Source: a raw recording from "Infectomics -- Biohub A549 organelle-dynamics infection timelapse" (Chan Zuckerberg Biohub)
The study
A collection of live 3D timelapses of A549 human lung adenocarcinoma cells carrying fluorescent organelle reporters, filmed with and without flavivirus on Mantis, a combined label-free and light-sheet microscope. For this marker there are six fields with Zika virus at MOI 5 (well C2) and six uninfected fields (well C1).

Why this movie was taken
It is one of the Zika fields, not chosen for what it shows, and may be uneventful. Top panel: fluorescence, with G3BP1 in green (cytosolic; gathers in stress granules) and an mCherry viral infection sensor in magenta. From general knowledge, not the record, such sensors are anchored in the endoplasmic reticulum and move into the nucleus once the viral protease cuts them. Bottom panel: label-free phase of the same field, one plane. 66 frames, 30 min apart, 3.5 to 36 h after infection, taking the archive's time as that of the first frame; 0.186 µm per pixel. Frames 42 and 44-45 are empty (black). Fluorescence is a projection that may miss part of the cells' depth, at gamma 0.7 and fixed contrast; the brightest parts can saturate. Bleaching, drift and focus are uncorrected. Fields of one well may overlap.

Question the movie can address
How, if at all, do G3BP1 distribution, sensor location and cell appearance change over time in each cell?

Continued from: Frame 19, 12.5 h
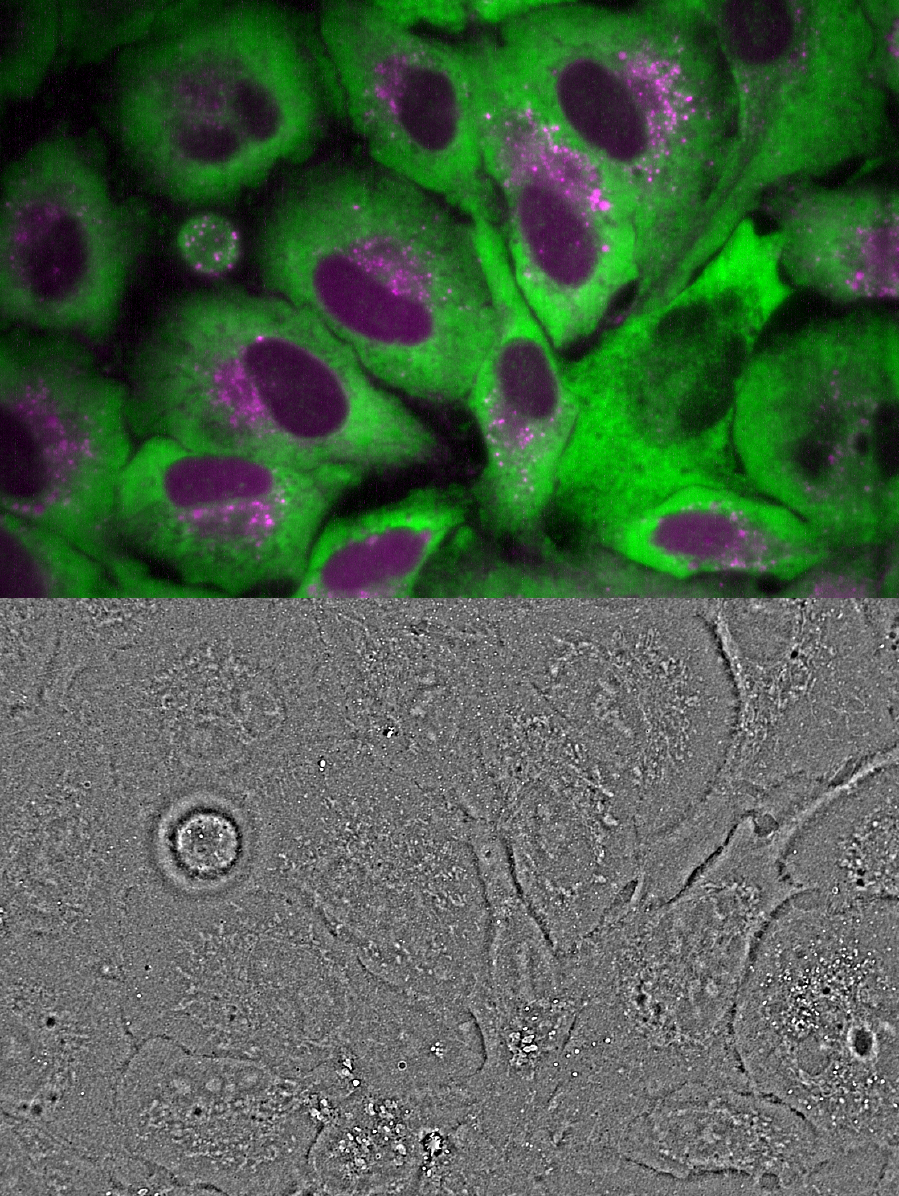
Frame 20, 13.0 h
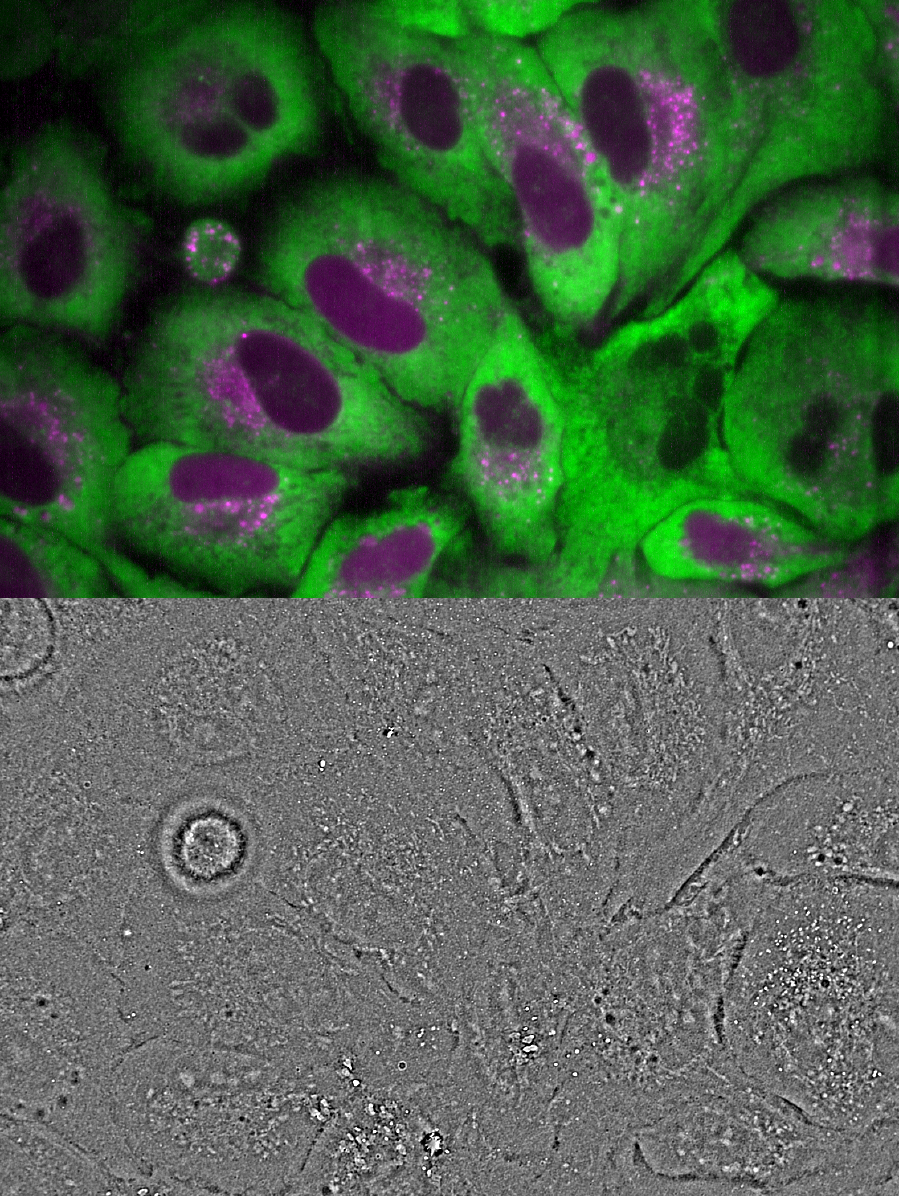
The central migrating cell completes its move by pulling in its rear. The tail squeezed between its neighbours retracts into a short, blunt cone, leaving a small cell-free opening where it lay, and the cell becomes compact. Its nucleus goes from a smooth oval to a lobed shape notched mainly on the rear side. Releasing the stretch probably slackened the nuclear envelope while retracting cytoplasm pushed in from behind. Viral remodelling is possible, but nuclear mCherry shows no rise and G3BP1 is still excluded, so neither cleavage nor envelope breakdown is indicated.

In the sensor-poor invader, the irregular G3BP1-free region resolves into two larger ovals and two small round compartments. These could be nuclear lobes, micronuclei or newly swollen vacuoles; with so little sensor, mCherry cannot tell them apart. Zika can cause vacuolation in other cells, but a nucleus bent by crowding fits too.

The gap daughter's nuclear signal holds, and G3BP1 remains free of stress granules.

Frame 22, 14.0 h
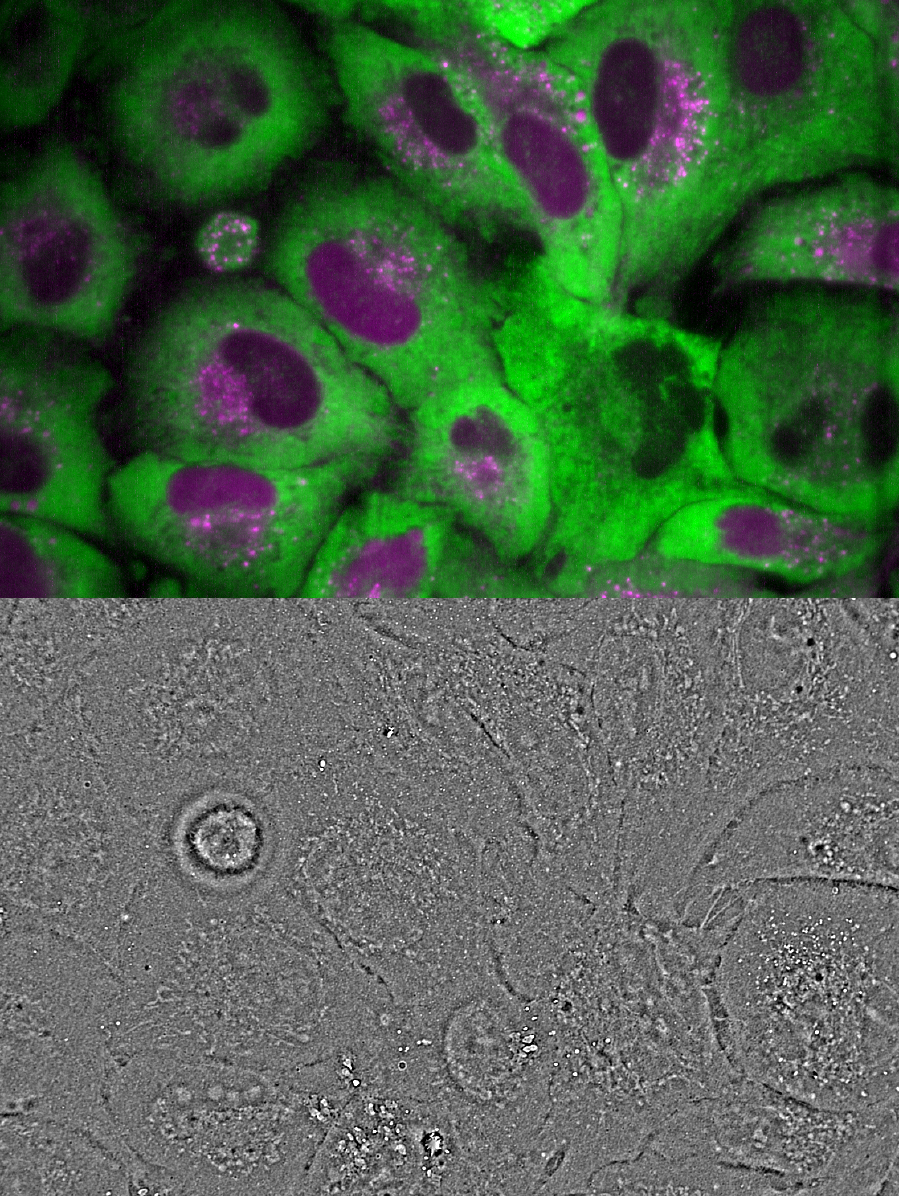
Nuclear mCherry is now climbing in a subset of cells, the first sign that the sensor may be being cut. In the lower-left cell and in the spread cell beside the shrunken sphere, nuclear signal has roughly doubled since 10 h. It is also rising in the gap daughter's probable sister and, more slowly, in the sensor-rich edge cell. The nucleus of the cell directly below the spread cell stays level over the same hours, so brighter imaging does not explain it. With a similar ER-anchored reporter, dengue-infected cells begin to gain nuclear signal around 8 h and uninfected cells do not (PMC9640912), so early protease activity is a fair reading.

The sensor-poor invader is re-aiming its migration. Its upper arm shrinks to a small corner, with thin fibres, probably retraction fibres, beside it by 14.0 h, while on the opposite side it pushes a ruffled lamella over or between its neighbours. A slit against the granular cell opens at 13.5 h and narrows again. Its ovals and round compartments join into one crescent crossed by fine G3BP1-rich strands, which favours a single, deeply folded nucleus, probably bent by cytoskeletal forces around a centrosome-organelle region.

The central migrating cell spreads sideways, its sensor puncta tightening in the notch of its lobed nucleus. Neither it nor the invader shows a convincing nuclear rise, and G3BP1 forms no stress granules.

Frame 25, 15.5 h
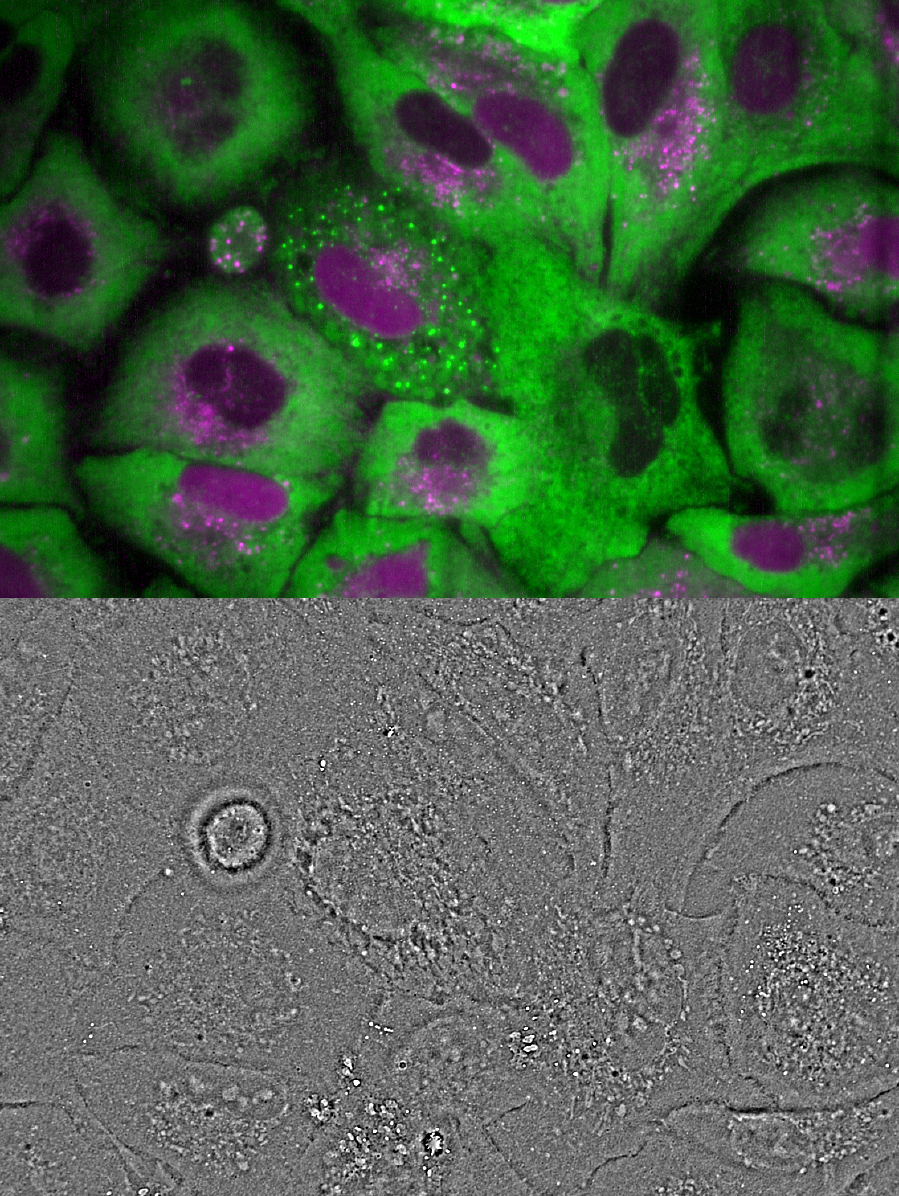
The first stress-granule-like response appears, confined to the spread cell beside the shrunken sphere. At 14.5 h its G3BP1 is still largely smooth, by 15.0 h it is finely mottled, and by 15.5 h it has gathered into dozens of bright cytoplasmic foci while the diffuse pool dims. That fits condensation of existing G3BP1 with mRNA from stalled translation, probably after eIF2α phosphorylation. Its nuclear mCherry has been climbing since about 11 h and is now more than twice its 10 h level, so the sensor began to report some four hours before the granules. That makes infection, with PKR sensing viral double-stranded RNA or ER stress, a likely trigger, though other stress remains possible. Its cytoplasm also coarsens in phase, and a few small G3BP1-free vacuoles appear at its edge, so wider injury is possible. Neighbours stay diffuse, arguing against a field-wide shock; the lower-left cell's nucleus is at least as mCherry-rich, yet its G3BP1 stays smooth.

The sensor-poor invader gathers small round G3BP1-free vesicles beside its nucleus, also visible in phase, so some vacuolation joins the nuclear folding. The central migrating cell flattens into a polygon, its nucleus still lobed.

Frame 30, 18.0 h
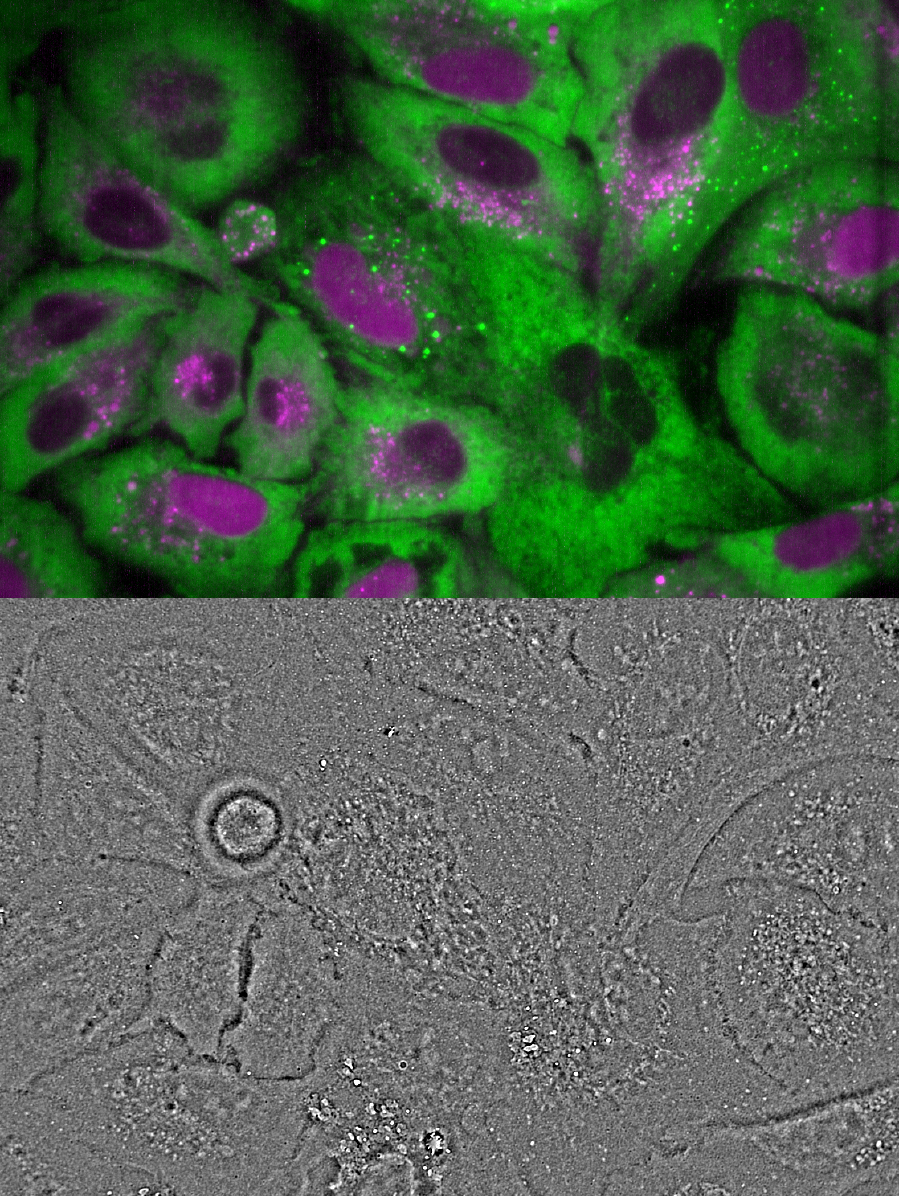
The stress response changes in one cell and begins in another, while two more cells divide. In the first responder, the dozens of foci thin to fewer granules, some larger, suggesting partial disassembly, fusion or both; its diffuse G3BP1 stays dim, so full recovery is not evident, and its nuclear mCherry keeps rising. Small foci appear in a second cell, at the upper right, by 17.5 h. This cell carries little sensor, but its dim nuclear mCherry has risen about threefold since 12.5 h, so here too the sensor shift precedes the granules, by roughly five hours, and infection becomes the likelier trigger.

Around the mCherry-rich nucleus at the lower edge, probably the gap daughter's sister, small G3BP1-free holes at 17.0 h widen by 18.0 h into large spaces inside a continuous G3BP1 rim. This looks like vacuolation, and no granules accompany it. Zika is reported to swell the ER into vacuoles in other cells (PMC6971992).

The cell at the left edge has chromosomes on a plate at 16.0 h and paired daughters at 16.5 h. The large cell below the shrunken sphere rounds by 17.5 h and splits by 18.0 h. In both, nuclei re-form and exclude G3BP1. The sphere stretches into a spindle at 16.5 h, then rounds up again, so it still holds together as a cell, although neighbours may have pulled it. The invader's nucleus becomes more deeply lobed.

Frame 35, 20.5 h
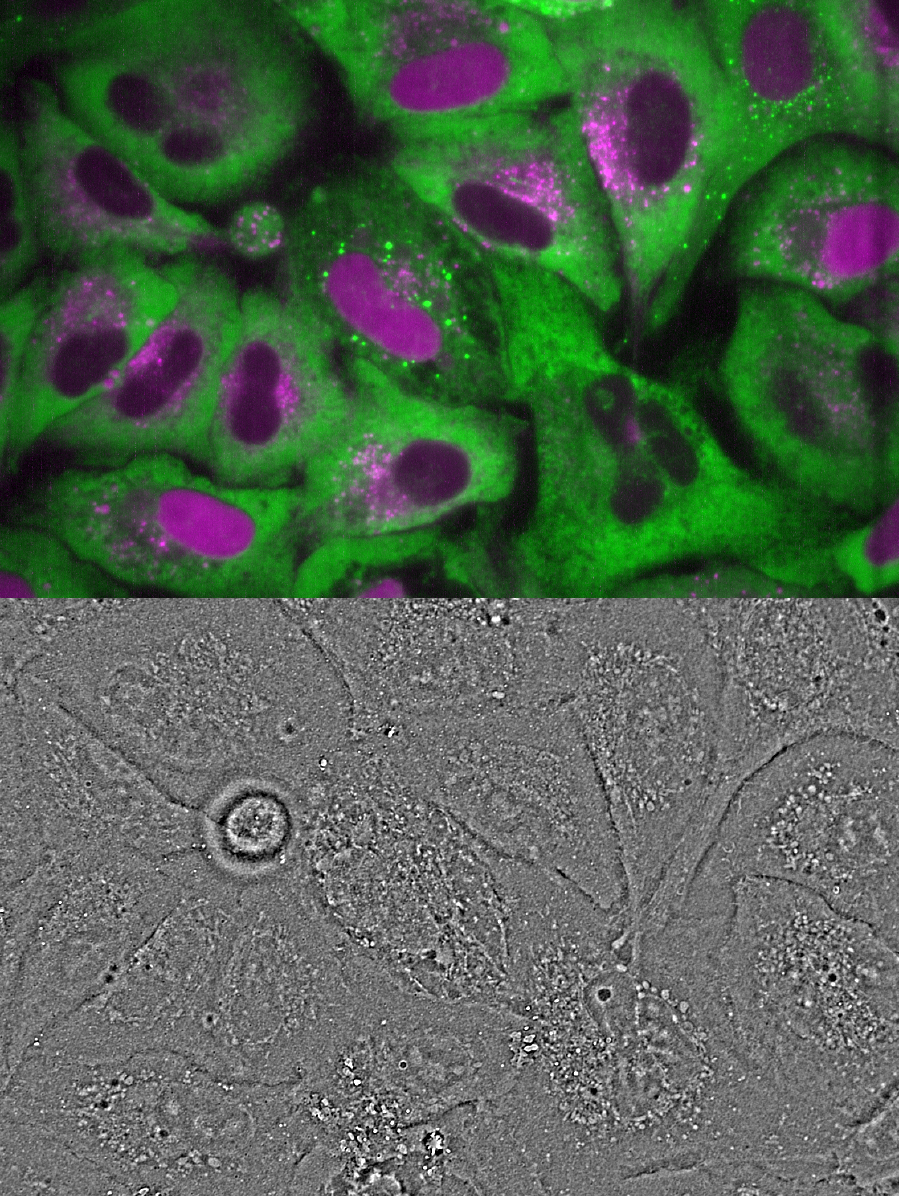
The stress-granule response now looks sustained in two cells without becoming a general response of the sheet. The first responder keeps bright, discrete G3BP1 granules in a dim cytosol through all 2.5 h, suggesting that translation has not fully recovered. The second keeps its smaller foci, more of them now beside its nucleus. Its nuclear mCherry changes little, so the trigger remains unproven.

The daughters below the sphere flatten, enlarge their nuclei and re-exclude G3BP1. Their nuclei stay mCherry-poor, so mitosis alone does not readily explain the persistently bright nuclei elsewhere. This modestly favours cleavage there, though expression differences remain possible.

The cell above the invader shifts its sensor cluster to the opposite side of its nucleus, probably by microtubule-based repositioning or nuclear rotation.

The invader withdraws from some neighbours, leaving gaps. A small G3BP1-rimmed body appears in one nuclear lobe by 20.0 h, matching a round phase structure, perhaps a vesicle pressed into a nuclear fold.

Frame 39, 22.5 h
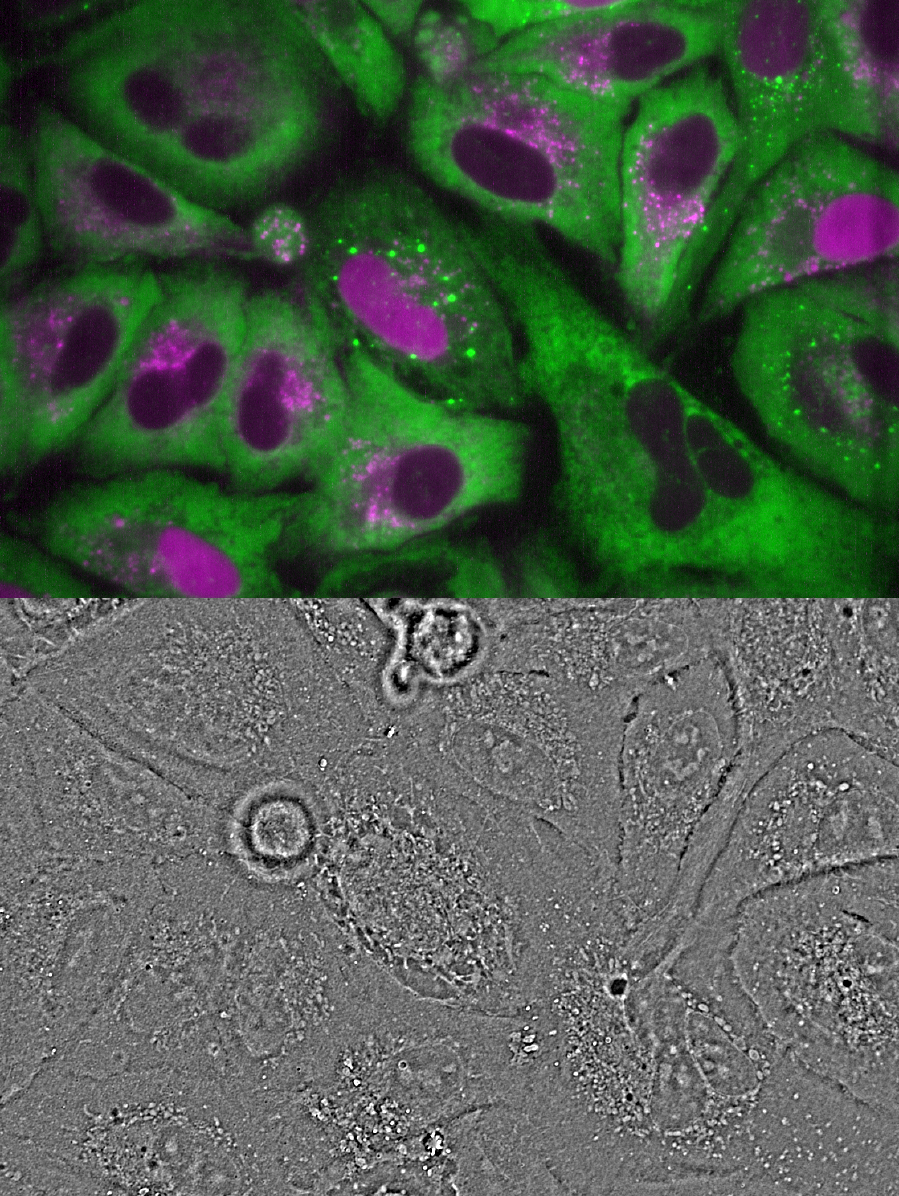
Death, division and stress now occur side by side. The strongly mCherry-nucleus cell at the upper edge, originally the sensor-rich cell at the sheet's edge, is still flat at 20.5 h and collapses by 21.0 h into blebbing, G3BP1-containing fragments around its mCherry-rich remnant, then shrinks to a rounded body. This suggests apoptosis; the nuclear sensor rose for hours beforehand, which fits viral killing without proving it. The neighbour above the invader instead divides, with two rounded daughters by 21.5 h, each holding sensor puncta, and both flatten by 22.5 h with mCherry-poor nuclei.

A third stress-granule responder condenses G3BP1 into dozens of foci between 21.5 and 22.0 h. It is the granular, vacuole-bearing cell that lay beyond the gap from the start, across the slit from the invader. Its G3BP1-free compartment at the field edge stays mCherry-poor, while a neighbour with a bright nucleus has no granules, so the two reports do not track each other. Dispersed virus sensing or signals from dying cells are possible triggers.

The invader's nucleus loses its G3BP1-rimmed body and smooths into an hourglass-shaped part and an adjoining oval, supporting reversible folding. Its sensor streak also disappears as the dividing neighbour's tail withdraws, so that signal probably belonged to the neighbour.

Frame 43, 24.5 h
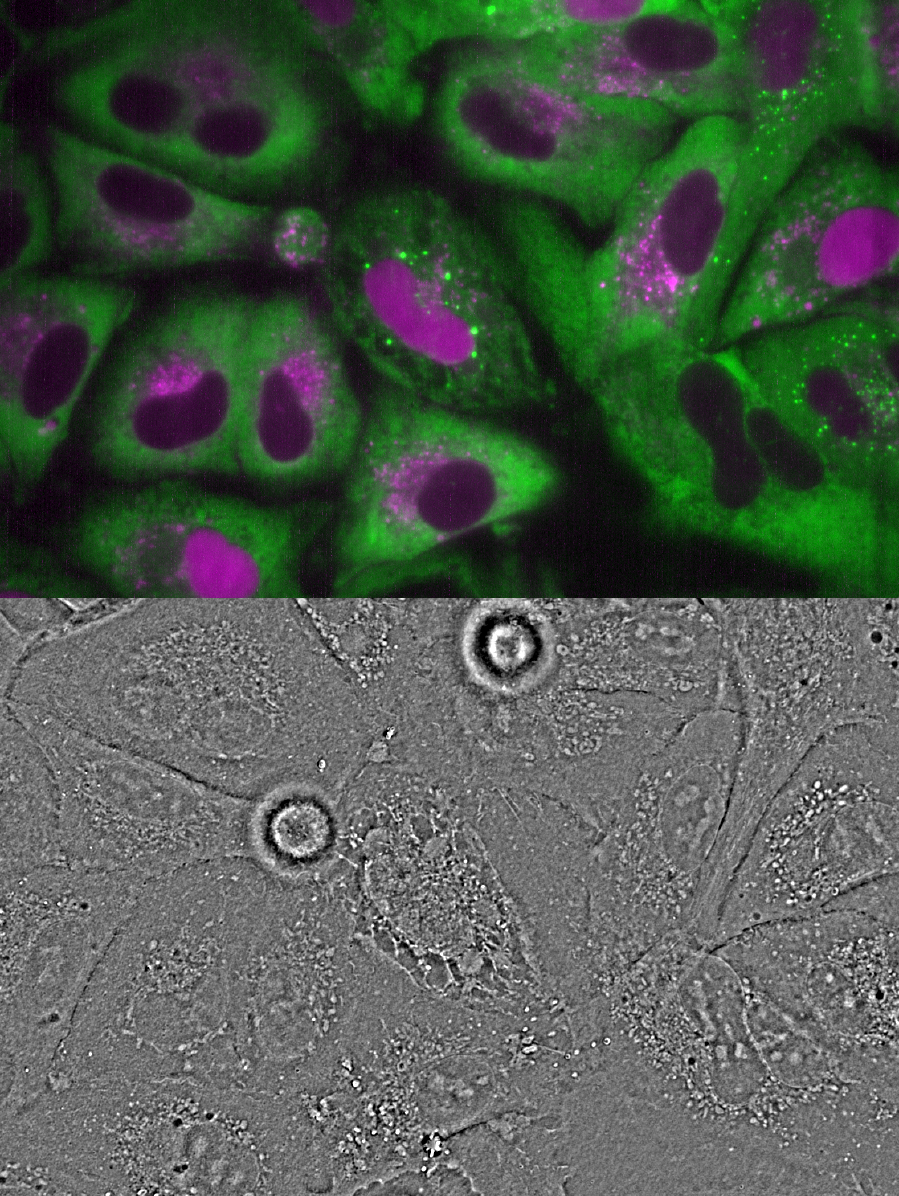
The first stress-granule responder is now vacuolating as well as stressed. Clear, rounded vacuoles enlarge along its margin in phase, and its dim G3BP1 is broken into strands, while fewer bright granules remain by 24.5 h. In other studies Zika swells the ER into vacuoles (PMC6971992). Together with this cell's mCherry-rich nucleus, that strengthens the case for infection, though general injury remains possible.

The third responder keeps its granules, now mostly beside a second G3BP1-free oval that becomes distinct from 23.5 h where sensor signal was diffuse. This oval carries moderate mCherry and may be its nucleus, or a second nucleus or lobe; the mCherry-poor compartment at the field edge could then be another lobe or a vacuole.

In the other two mCherry-bright cells, G3BP1-poor zones lie beside the nuclei without granules. These could be viral replication compartments, but crowded organelles would also displace cytosol.

The dead cell rounds fully and loses its fluorescence, perhaps through membrane leakage or by lifting out of the imaged depth. The recently divided cell spreads against or over the invader, closing their slit.

